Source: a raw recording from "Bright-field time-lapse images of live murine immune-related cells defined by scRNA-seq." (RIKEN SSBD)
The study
The depositors filmed single live mouse cells in bright field, then isolated each with an automated cell picker and profiled it by single-cell RNA sequencing, which gave its type. One set covers three cell lines (T cell, leukemia, hematopoietic progenitor); the other covers primary CD4+ T, CD8+ T and B cells from blood.

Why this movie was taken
It is one recording of many in a collection that pairs live-cell images with sequencing-defined types; it was not chosen for any event. It shows one cell typed as the T cell line, from the three-line set, imaged as a mixture (inferred from the file name). Greyscale transmitted light, Nikon Ti2-E, 20x objective, one focal plane; no fluorescent marker, so brightness is optical contrast and depends on focus. 30 frames, 1 min apart, 0 to 29 min. The 32 x 32 µm crop appears re-centred on the cell in each frame (inferred), so travel across the dish cannot be read. Frames were enlarged 4x from 0.32 µm pixels, with fixed contrast and no averaging. No treatment or stimulus is recorded; medium, temperature and substrate are unknown.

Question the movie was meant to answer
What do the outline, size and internal texture of a cell of this type look like in bright field, and do they change over about half an hour?

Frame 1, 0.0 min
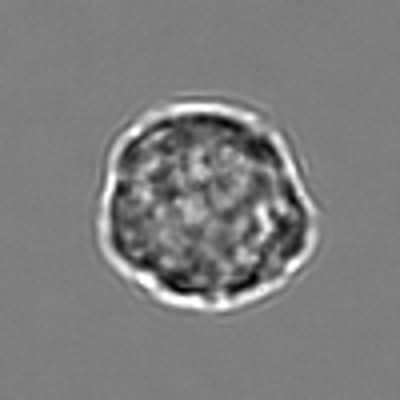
This is a single cell of a mouse T cell line, a lymphoid cell that grows in suspension and, in this movie, has received no recorded stimulus. Such cells usually carry a large nucleus within a thin shell of cytoplasm holding mitochondria, vesicles and the centrosome. Beneath the membrane, an actin-myosin cortex holds the cell round under tension, and local loosening or contraction of that cortex lets the edge bulge or pull in. With no label, contrast comes from refractive index and focus, so organelles cannot be named from brightness alone. The recording asks how stable the cell's outline, size and internal texture are over half an hour.

The cell now looks intact and rounded, with a continuous, sharply refractile margin and no detached fragments. It spans about 17–18 µm including its bright rim, far larger than a resting blood T cell and in keeping with a growing line. Its cortex is not uniformly tense: the outline is gently lobed, with one blunt bulge on one flank and shallow dents elsewhere. Granular material fills the interior, and no nuclear border is clear. A bright curved structure beside the bulge may mark the nuclear edge, with a pocket of organelle-rich cytoplasm outside it, but that is a guess. One frame cannot show whether the bulge is growing or retracting.

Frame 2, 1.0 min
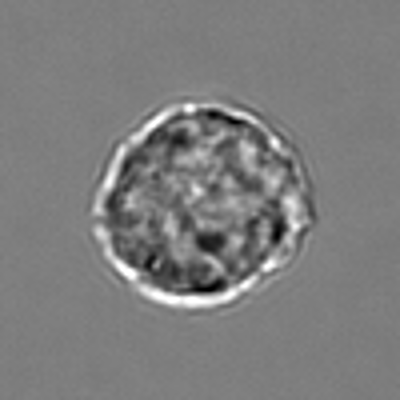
The cell's surface is being remodelled within a minute while its overall size holds, which points to local changes in the cortex rather than swelling or shrinkage. The shallow dents have mostly smoothed out and the body is rounder. On the flank that carried the blunt bulge, the dark, granular pocket is replaced by a thin, pale fringe ending in a small point. Probably the cytoplasm there was drawn back as cortical actomyosin contracted, leaving a thin membrane fold or small bleb. A roll of the unattached cell could also have turned a different part of the surface into profile.

The interior is rearranged too: the bright curved structure is no longer recognisable, and a dark patch with a bright arc beside it now lies deeper in the cell. That weakens my guess that the curve marked the nuclear edge. Organelle movement, rotation or a slight focus shift could each explain so complete a change, and one interval cannot separate them.

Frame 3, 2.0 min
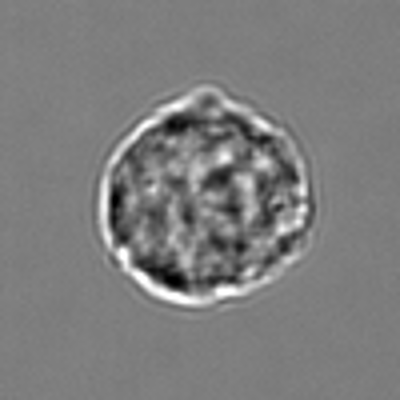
The cell has pushed out a small protrusion at a new site, about a quarter of the circumference from the pale fringe, while the body keeps nearly the same diameter. The smooth, domed cap is roughly 3 µm wide and 1.5 µm tall. Its smooth shape fits a bleb, in which pressure drives cytoplasm under membrane where the cortex has weakened or detached. Its contents are scarcely paler than the cytoplasm beneath, and the cap is too small in this image to tell whether it holds fewer granules, so fluid filling is not shown. An actin-driven ruffle seen edge-on remains possible.

On the earlier flank, the small point has gone and granular material again lies close to the margin, so that fold was short-lived. Retraction there and bulging elsewhere would suit a cortex whose weak spots shift within a minute, though a roll could also bring an existing bump into profile. The deep dark patch and its arc cannot be traced into the new texture, so rotation, organelle movement and focus remain unresolved.

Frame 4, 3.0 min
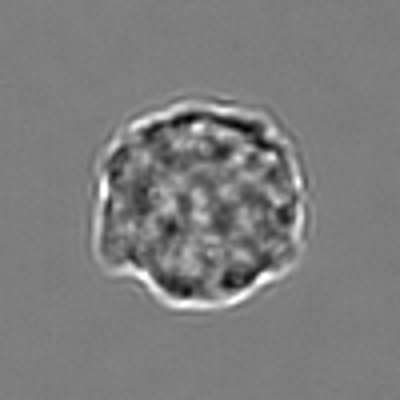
The cell has lost its small domed cap and now bulges at other sites, so protrusions here appear and vanish within about two minutes. Such a short life suits blebbing, in which cortex re-forms under the raised membrane and actomyosin pulls it back, more than a lasting actin-driven protrusion. Where the cap stood, the margin is low and gently angled, with dark material close beneath it.

Roughly a third of the circumference away, the cell has a broader, blunt lobe bounded by a sharp notch. The notch lies near a small bright kink in the earlier rim, so the cortex may have stayed tight there while its neighbour yielded. A paler shoulder and shallower dent mark the opposite flank. The span stays near 17 µm, arguing for redistribution of cytoplasm rather than marked swelling. Rolling could still hide the cap or bring the lobe into profile, and the interior, again without traceable landmarks and slightly softer in contrast, cannot settle this.

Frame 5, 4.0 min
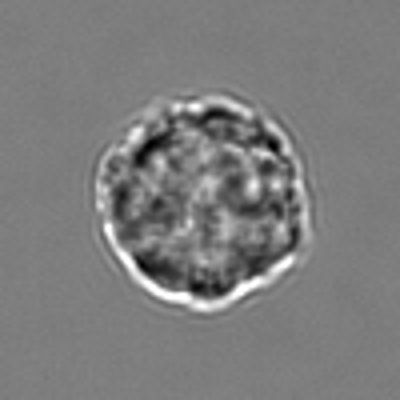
The T cell has flattened the broad lobe and erased its notch within a minute, so that flank now runs as a smooth, thick, refractile edge. This is probably the cortex re-forming and contracting there, as expected of a retracting bleb. The dark band just inside that edge adds little, because a bright refractile rim is optically paired with one, even in cells with quiet surfaces. The opposite half looks looser: its margin is broken into several low bumps, and next to the retracted lobe a pale fringe 1–2 µm deep lies outside a dark curved band, perhaps membrane raised off denser cytoplasm. The cell still spans about 17 µm, so again the volume seems to be shifted around rather than gained.

A slight turn could instead have carried the old lobe round to become the pale fringe, and focus may exaggerate the contrast between the two halves. Inside, a thin bright arc now sets off a granular pocket beneath the bumpy margin. It resembles the curve at the start, which modestly revives the nuclear-edge guess, but they cannot be shown to be the same structure.

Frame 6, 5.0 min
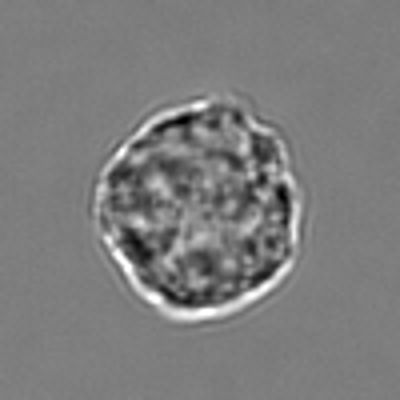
The T cell has now tightened the flank that looked loose a minute ago: the pale fringe and neighbouring bumps are replaced by a nearly straight, refractile edge. The earlier broad lobe was replaced by a similar edge, so cortex re-forming and contracting under raised membrane is again the likely cause. The opposite margin has stayed smooth and thick, so not every part of the surface is changing each minute.

The bulging is now concentrated in a lobe 3–4 µm wide beside a sharp notch, within the previously bumpy half. Its contents are dark and granular, so organelles have either entered this bulge or were already there. A beaded bright line sets the lobe off from the interior, but it cannot be matched to the previous arc and gives the nuclear-edge guess little support. The outline is slightly longer in one direction and narrower in the other, which favours reshaping over swelling, though a roll could contribute.

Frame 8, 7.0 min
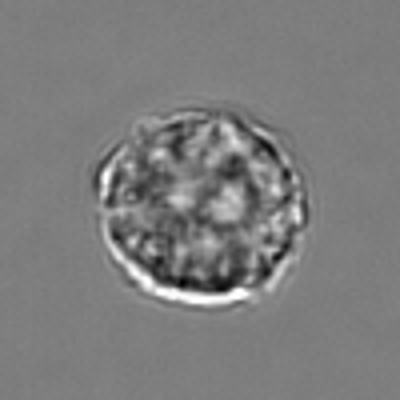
The T cell has drawn in its lobe and shortened along its longer axis, reversing the slight elongation of the last note. At 6 min the lobe and notch had already merged into a rounder outline, while a blunt point, seen only in that frame, stood on the opposite, thick-rimmed side. So that side also yields at times. Cortical tension probably pulled both back, as in earlier retractions.

Most of the shortening came in the last minute, by about 2 µm to 16 µm, with little change across, and the outlined area fell by about 7 per cent. The cell may have thickened in depth or tilted, so this need not be volume loss. A pale bump about 2 µm wide now marks another flank, and a narrow cleft or fold another. The partly reversed rim contrast suggests that focus or tilt also changed.

A smooth dark curve some 8 µm long capped one side of the interior at 6 min, the best nuclear-edge candidate yet, but it has gone. The pale, dark-edged central patch cannot be identified.

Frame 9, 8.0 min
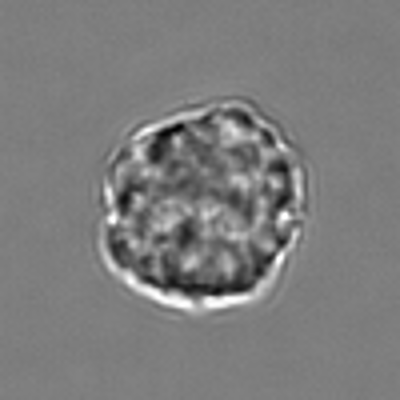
The T cell has again shifted its surface bulging to a new place while pulling in the old one. The pale 2 µm bump is gone, replaced by a nearly straight, refractile edge, as after earlier retractions, so cortex has probably re-formed and contracted there. Next to it the margin now rises into a broad, blunt shoulder. The cell has lengthened along that direction by about 1.5–2 µm and narrowed by about 1 µm or more across, which undoes the last shortening and supports reshaping over volume loss.

The cleft seen a minute ago persists as a pinched notch within about 1 µm of its former place, and a second notch now indents the opposite flank where the rim was already uneven. A locally tight or folded cortex could explain both; nothing else suggests division. The lasting cleft argues modestly against a large roll, yet the central pale patch has disappeared, so organelle movement or focus change becomes likelier for the interior.

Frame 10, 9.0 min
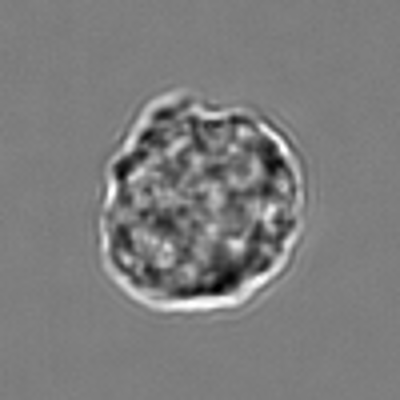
The T cell has pushed out a blunt lobe about 2 µm beyond the edge that looked freshly tightened a minute ago, so contraction at one site does not keep it from yielding again soon after. Its neighbour did the reverse: the broad shoulder has become a shallow dent with a bright rim, which gives the lobe a sharp step on that side. Cortex probably contracted at the dent while it loosened alongside, and cytoplasm moved between them. Dark granular material lies within the lobe, so it is not a clear, organelle-free bulge. The cell is only slightly longer in this direction and about as wide as before, which fits reshaping.

The two opposite notches have largely opened out, so neither was a lasting furrow. A bright spot and a slight angle remain near one, which argues against a large in-plane turn, though tilt is possible. The interior texture has changed again, with no traceable nuclear border.

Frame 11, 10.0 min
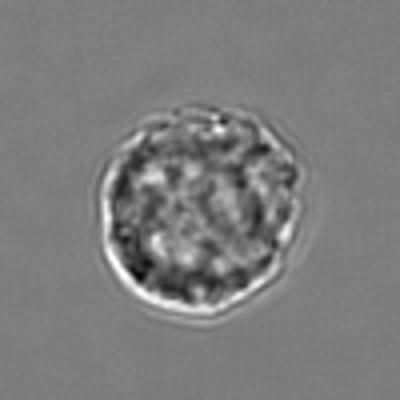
The T cell has pulled in its blunt lobe, seen in one frame only, and the neighbouring dent has filled out, leaving a low, rounded margin across both. As in earlier retractions, cortex probably re-formed and contracted under the lobe while the tight strip beside it relaxed. The filled dent has a thin, uneven double edge about 1 µm deep with a bright spot, which could be slack or folded membrane. The cell shortened by somewhat under 1 µm along the lobe's direction without widening, so it may have thickened in depth or tilted; volume loss is not shown.

The opposite, flattened margin has rounded out to a blunt corner, and one flank now has a small bump above a notch, so weak spots keep moving. Outside that flank lies a very faint, pale shelf reaching about 1.5 µm beyond the rim, perhaps thin membrane or an out-of-focus part of the surface; it is broader than the rim's ordinary optical halo.

Inside, a dark, broken band surrounds a paler, softer centre about 9–10 µm across, with a granular pocket outside it near the bump. This could be the nucleus within organelle-rich cytoplasm, modestly reviving that guess, but focus could also produce it.

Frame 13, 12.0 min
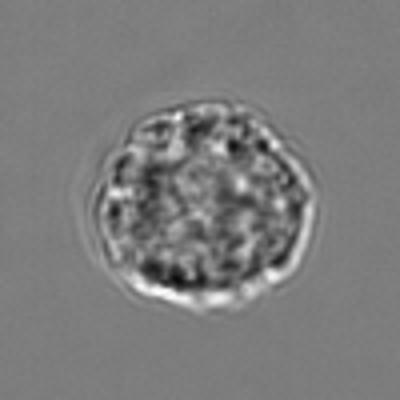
The T cell has turned the small bump of 10 min into a broad, angular lobe and then drawn most of it back. The lobe appeared by 11 min, lengthening the cell on that axis by about 2 µm with little change across, and has since shrunk to a blunt point, with about half of that gain lost. Weak cortex probably yielded, then re-formed and contracted.

Next to the lobe, a straight bright line briefly lay about 1 µm inside the flattened margin, then vanished as that flank rounded out. In other blebbing cells, old cortex can remain as such a line beneath lifted membrane; a surface fold is an alternative.

The opposite flank, thick-rimmed until 11 min, now has a thin, doubled edge with granular material against it and a low bump nearby. Cortex may have loosened there too, though tilt or focus could thin the rim. A very faint arc lies just under 2 µm outside this flank at both 11 and 12 min, so it may carry a thin membrane fold; the shelf at 10 min lay on the other side. An out-of-focus edge could look alike. The band-and-centre pattern did not persist, weakening that nuclear guess.

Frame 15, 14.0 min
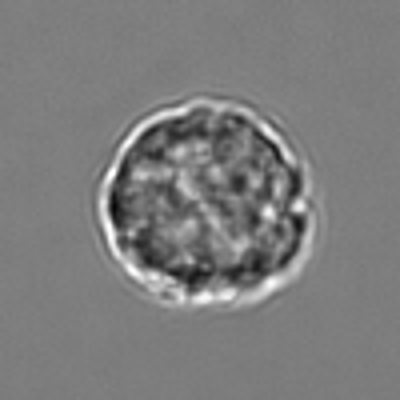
The T cell has tightened much of its surface and become nearly round, about 17 µm across both ways. The remaining blunt point was gone by 13 min, replaced by a smooth, curved rim, so its retraction is complete. The opposite flank, thin-edged at 12 min, was notched at 13 min and is now a thick, continuous edge with dark material against it. The cortex probably re-formed and contracted there, although focus could also thicken the rim.

The cell has not settled: a dent and a blunt corner present at 13 min have filled or rounded out. Near the old point, a bright spot now interrupts the margin, perhaps a small fold or pinch. Elsewhere a granular, doubled fringe about 1 µm deep may be membrane lifted from the cortex.

Inside, a pale oblique streak about 7 µm long crosses the centre, where shorter streaks lay at 13 min. It could be a nuclear fold, a surface crease or aligned organelles; there is no cleavage furrow to suggest division.

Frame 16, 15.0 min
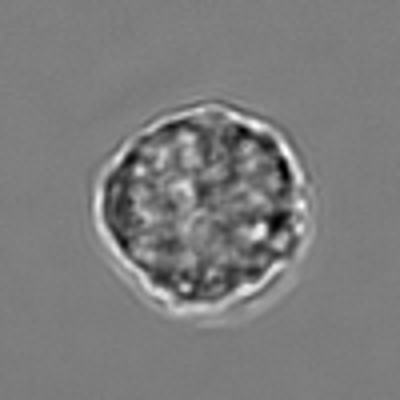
The T cell has probably loosened its surface along one flank while tightening the flank beside it. Where the margin was thick and bright a minute ago, a sharp, nearly straight edge now bounds the granular cytoplasm, with a smooth, pale crescent about 1 µm deep outside it. This fits a shallow, broad bleb: membrane lifted from cortex that still holds organelles back, letting mostly fluid through. A thin actin-rich fold, or a tilted, out-of-focus cell edge, could look similar.

Next to it, the granular doubled fringe has become a single refractile rim, as expected if membrane and cortex came together again. The cell remains about 17 µm across but is more angular, so tension is uneven without clear swelling.

The bright spot interrupting the margin is now a short beaded stretch in nearly the same place, with a bright body and dark patch just inside, which argues modestly against a large in-plane turn. The central oblique streak is gone, so a lasting nuclear fold is unlikely unless focus or tilt has hidden it.

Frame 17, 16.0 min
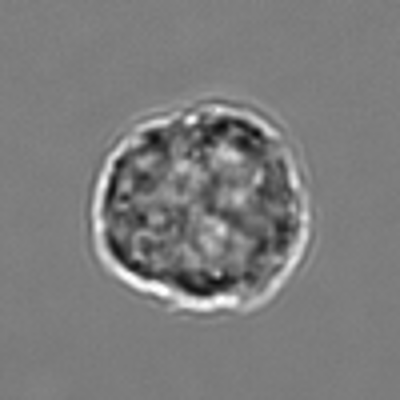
The T cell has probably closed most of its shallow bleb while loosening a different flank. The straight inner edge is gone, and a single thin rim now lies near the crescent's former outer edge, with granular material behind it. Organelles probably entered the space as the old cortex broke down and new cortex formed under the membrane. A pale pocket and a small step in the rim remain at one end, so closure looks incomplete there. The adjoining margin is thick and bright, which may reflect tight cortex or simply focus.

The beaded stretch has become a continuous rim, but a similar bright spot now sits in a notch about a quarter of the circumference away. A new fold or a sizeable roll could explain this, so its earlier persistence is weaker evidence against rolling. Between the two sites, once-thick rim is thin and partly doubled, perhaps loosened cortex. The cell spans about 17–18 µm, without swelling. A new hooked line inside, about 2 µm across, is too small to outline the nucleus.

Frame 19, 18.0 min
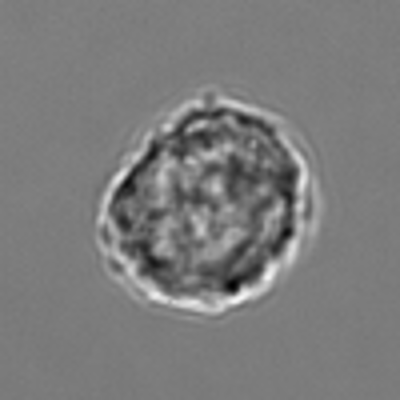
The T cell has probably loosened its surface on two roughly opposite flanks while drawing in the sides between them. The body was nearly round, about 17 µm across. It now measures roughly 18–18.5 µm along the axis joining those flanks and 16 µm across, which fits reshaping, although its depth is unseen. A pale fringe about 1 µm deep appeared on one flank by 17 min and remains outside a dark, continuous inner edge. The other flank had a notch and small bump at 17 min and now has a doubled edge enclosing small dark pockets. Both suit membrane lifted from, or folded over, cortex that still holds organelles back.

The step left by the earlier bleb had smoothed out by 17 min, and that margin is now beaded. A tiny nub also projects from the surface.

A bright granule stayed near the margin, moving under 1 µm, from 16 to 17 min. That argues against a large roll then, but the granule is now lost. Inside, no nuclear border is traceable.

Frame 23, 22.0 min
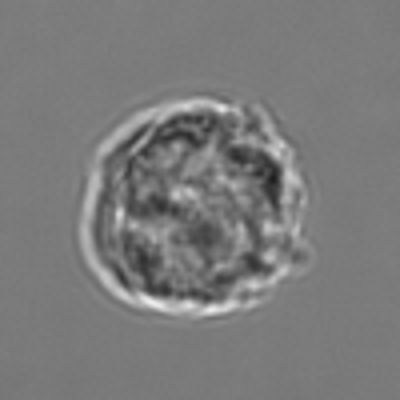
The T cell has probably raised its broadest membrane bulge so far while crumpling the opposite side. Its outer rim now runs smoothly for about half the circumference, 1.5–2.5 µm outside a bright, broken inner line, with relatively few granules between. This suits a broad bleb: membrane lifted by pressure, fluid let through, and old cortex left behind as the inner line. A tilted or overlapping fold could look similar. A smaller, granular bulge stood on this flank at 21 min, so it probably spread along the margin within a minute.

The opposite edge is ragged, with a notch and a nub about 1 µm wide, perhaps slack membrane folded by a contracting cortex. The surface never settled in between. At 19 min the side carrying the nub at 18 min had grown a pale fringe 1–2 µm deep, gone by 20 min. The doubled flank of 18 min had closed at 19 min but was doubled again at 20 min, with an inner edge 1–2 µm inside the rim. The body was then about 16 by 18 µm; it is now roughly 19 by 17.5 µm, and bleb and folds may explain the larger outline without true swelling.

Another flank showed a doubled edge about 1 µm deep at 21 min that has since closed to a thick rim. No nuclear border is traceable.

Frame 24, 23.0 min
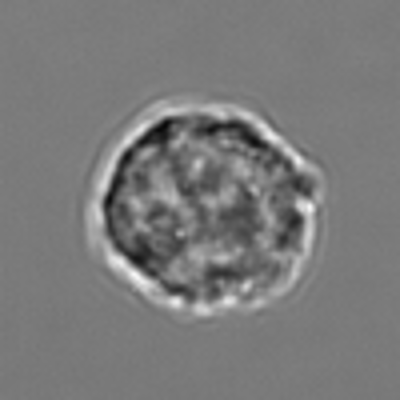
The T cell has closed its broadest bleb within a minute and smoothed most of the crumpled side opposite. The bright inner line and sparse space are gone, replaced by a single refractile rim, so membrane and cortex have probably come together again. Only a faint fringe remains outside part of that rim. The outline encloses the same area as before and is still 17–17.5 µm across its narrow axis, although the bleb was up to 2.5 µm deep. That fits granular cytoplasm filling the bleb as new cortex formed. Retraction of the bleb is possible only if cytoplasm also refilled the opposite side.

On the formerly ragged flank, the slack folds have been taken up except for a blunt bump about 2 µm wide, with dark contents and a bright notch beside it; across this bump the cell now spans about 19 µm. It lies several micrometres from the earlier nub, so it may be new, or that nub moved by a roll. A neighbouring margin has become beaded, perhaps with small folds. The internal texture has changed again, and no nuclear border is traceable.

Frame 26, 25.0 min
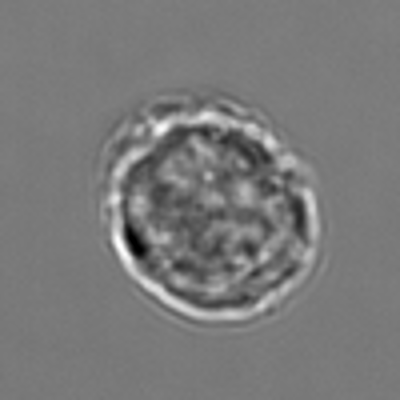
The T cell has probably lifted membrane along more than a third of its margin, after a brief quiet spell. By 24 min the blunt bump and its notch had gone, the beaded stretch had smoothed into a continuous rim, and the body was nearly round, about 17.5–18.5 µm across, so slack surface seems to have been taken up.

A scalloped fringe 1–2 µm deep, with a faint outer edge and pale and dark pockets, now lies outside a bright inner line. Unlike the single smooth bleb at 22 min, it suggests several shallow blebs side by side, though a ruffled membrane fold or a tilted edge could look similar. The granular body inside it is only about 16 µm across, so cytoplasm may have shifted rather than the cell swelling.

The opposite margin has tightened into a smooth, thick rim. Because the surface and interior offer no landmark that lasts from 23 min, a turn of the cell over these two minutes cannot be excluded. A new oblique line about 5 µm long, inside another flank, could be old cortex, a fold or part of the nuclear edge.

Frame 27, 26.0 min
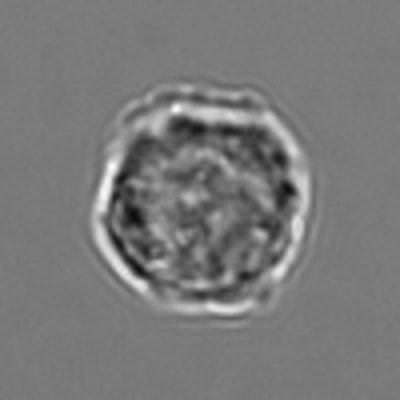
The T cell has kept part of its lifted membrane for a second minute while drawing in both ends of it. The fringe now covers roughly a fifth of the margin, as two or three low, merged domes still 1–2 µm deep. On either side a single refractile rim lies against the cytoplasm, so membrane and cortex have probably come together there. Beneath the remaining fringe, the inner edge has straightened into a thick band, perhaps cortex contracting or re-forming under the blebs. Presence in two frames does not separate bleb from ruffle: in other cells a bleb grows for 10–30 s and then retracts over 1–2 min (PMC4632591), long enough to be caught twice. A ruffled fold remains possible.

The opposite margin, smooth a minute ago, is flatter and more angular, with a loosened-looking corner and a line about 2 µm inside it. The body inside the fringe remains near 17–18 µm, without clear swelling.

The oblique line has gone. A curved line about 8 µm long now separates a paler centre from granular material near the fringe, a plausible nuclear edge, though similar curves have not lasted.

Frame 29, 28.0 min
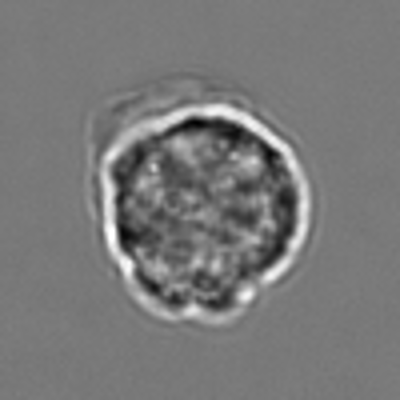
The T cell has probably spread a thin membrane sheet from one flank after briefly retracting the fringe of 26 min. By 27 min a smooth, thick rim had replaced that fringe, so membrane and cortex had probably come together. A pale, angular veil up to about 3 µm deep now covers roughly a third of the margin, on much the same side. Its refractive contrast is barely above the medium, so it is thin or nearly organelle-free, and the thick rim beneath still holds the granules back. Faint lines and a cornered edge suit a folded actin-rich ruffle at least as well as a fluid-filled bleb, making ruffling more plausible for the earlier scalloped fringe too.

Opposite, a small nub with a notch at 27 min has given way to two shallow lobes separated by bright pinches, probably yielding cortex between tighter strips. The body inside the veil remains about 16.5–17.5 µm across, without clear swelling. The curved inner line has gone, weakening that nuclear-edge candidate, though focus may have shifted.

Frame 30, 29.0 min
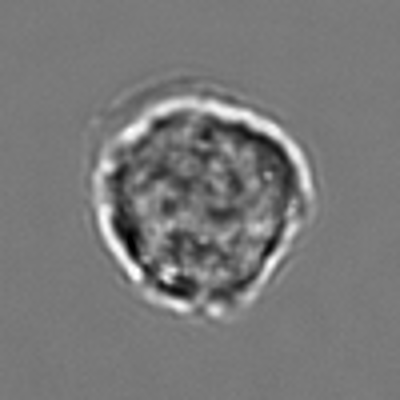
The T cell has kept its membrane veil for a second minute, but in a smoother, shallower form. The cornered edge and most internal lines have given way to a faint arc a little over 2 µm outside the rim. The gap between rim and veil has therefore narrowed, and the dark band inside the rim is broken; cytoplasm may be filling the space or the fold may be slackening, and the re-centred view cannot show which edge moved. The smoother arc makes a fluid-filled bleb plausible again; diffraction may exaggerate the faintest edge.

Opposite, the two lobes have largely merged, leaving a bright pinch beside a gap in the rim. The neighbouring flank has straightened up to a new blunt corner with a thin, doubled edge, suggesting tightened cortex next to a yielding spot. The body is about 17.5 µm across both ways.

Over 29 minutes this cell has stayed intact and mostly near 16–19 µm across, while its outline changed almost every minute. Its internal texture never revealed a lasting nuclear border. Successive textures match no better, at any in-plane rotation, than textures 12 minutes apart, so the movie cannot separate organelle movement, rolling and focus.

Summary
This T-line cell probably stays rounded because a contractile actin-myosin cortex presses on its cytoplasm. Where the cortex weakens, pressure can lift the membrane; where it re-forms and contracts, the bulge is pulled back. These mechanisms are known from other blebbing cells and inferred here.

The cell began gently lobed (0 min), raised a small cap at 2 min and lost it by 3 min. Until about 12 min it mostly made blunt, granular lobes, several seen in one frame only, with faint arcs outside the rim at 10–12 min. It became nearly round at 14 min, formed a shallow, pale crescent at 15 min, and lengthened to about 18.5 by 16 µm at 18 min. A pale fringe at 19 min came and went. Its broadest bulge, at 22 min, spanned half the margin and was up to 2.5 µm deep. It was closed by 23 min, with no loss of outlined area. A scalloped fringe at 25–26 min and a thin veil at 28–29 min may be ruffles or blebs.

The cell stayed intact throughout. Some apparent changes could come from rolling, tilt or focus.

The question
The movie answers the question partly. The outline and size are clear: this cell is rounded but irregular, with a refractile rim, and its outline changes almost every minute (compare 0, 5, 12, 22 and 29 min). It stays mostly about 16–19 µm across with its rim, without clear swelling, although depth and therefore volume are unseen. A bump's position is nearly forgotten within one to two minutes, so frames a minute apart undersample the motion.

The interior is granular and mottled in every frame, but no nuclear border lasts; the curves at 6 and 26 min were lost. Its pattern cannot be matched from one minute to the next at any in-plane rotation, whereas that of another T-line cell on the same plate often can. One focal plane and a possibly rolling cell prevent assigning those changes to organelle movement. That other cell also lifts doubled rims, so the restless surface is not unique, but a few cells cannot show what is typical of the line.

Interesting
1. Membrane protrusions differ in form: granular lobes, clear crescents, scalloped fringes and faint veils. The cell may make both blebs and actin-rich ruffles. Lifetimes do not separate them here, since a bleb can take 1–2 min to retract after 10–30 s of growth (PMC4632591), about the interval between frames. Confidence is low. Image labelled membrane and F-actin every few seconds, then inhibit myosin II or Arp2/3.

2. At 15 and 22 min, an inner line separates granular cytoplasm from a clearer outer space. Old cortex may hold organelles back while fluid passes, and at 23 min granules may have filled the space. Confidence is moderate for the separation, low for its cause. Label cortex, membrane and mitochondria in three dimensions.

3. The missing nuclear border and untraceable texture could mean that this large cell is in or near mitosis. Another T-line cell in the set, equally untraceable inside, went on to elongate and pinch near its middle. Against this, no furrow forms here, and blebs are rarely seen in early mitosis (PMC7423972); rolling or focus could also scramble the texture. Confidence is low. Add a live DNA dye and film for longer.

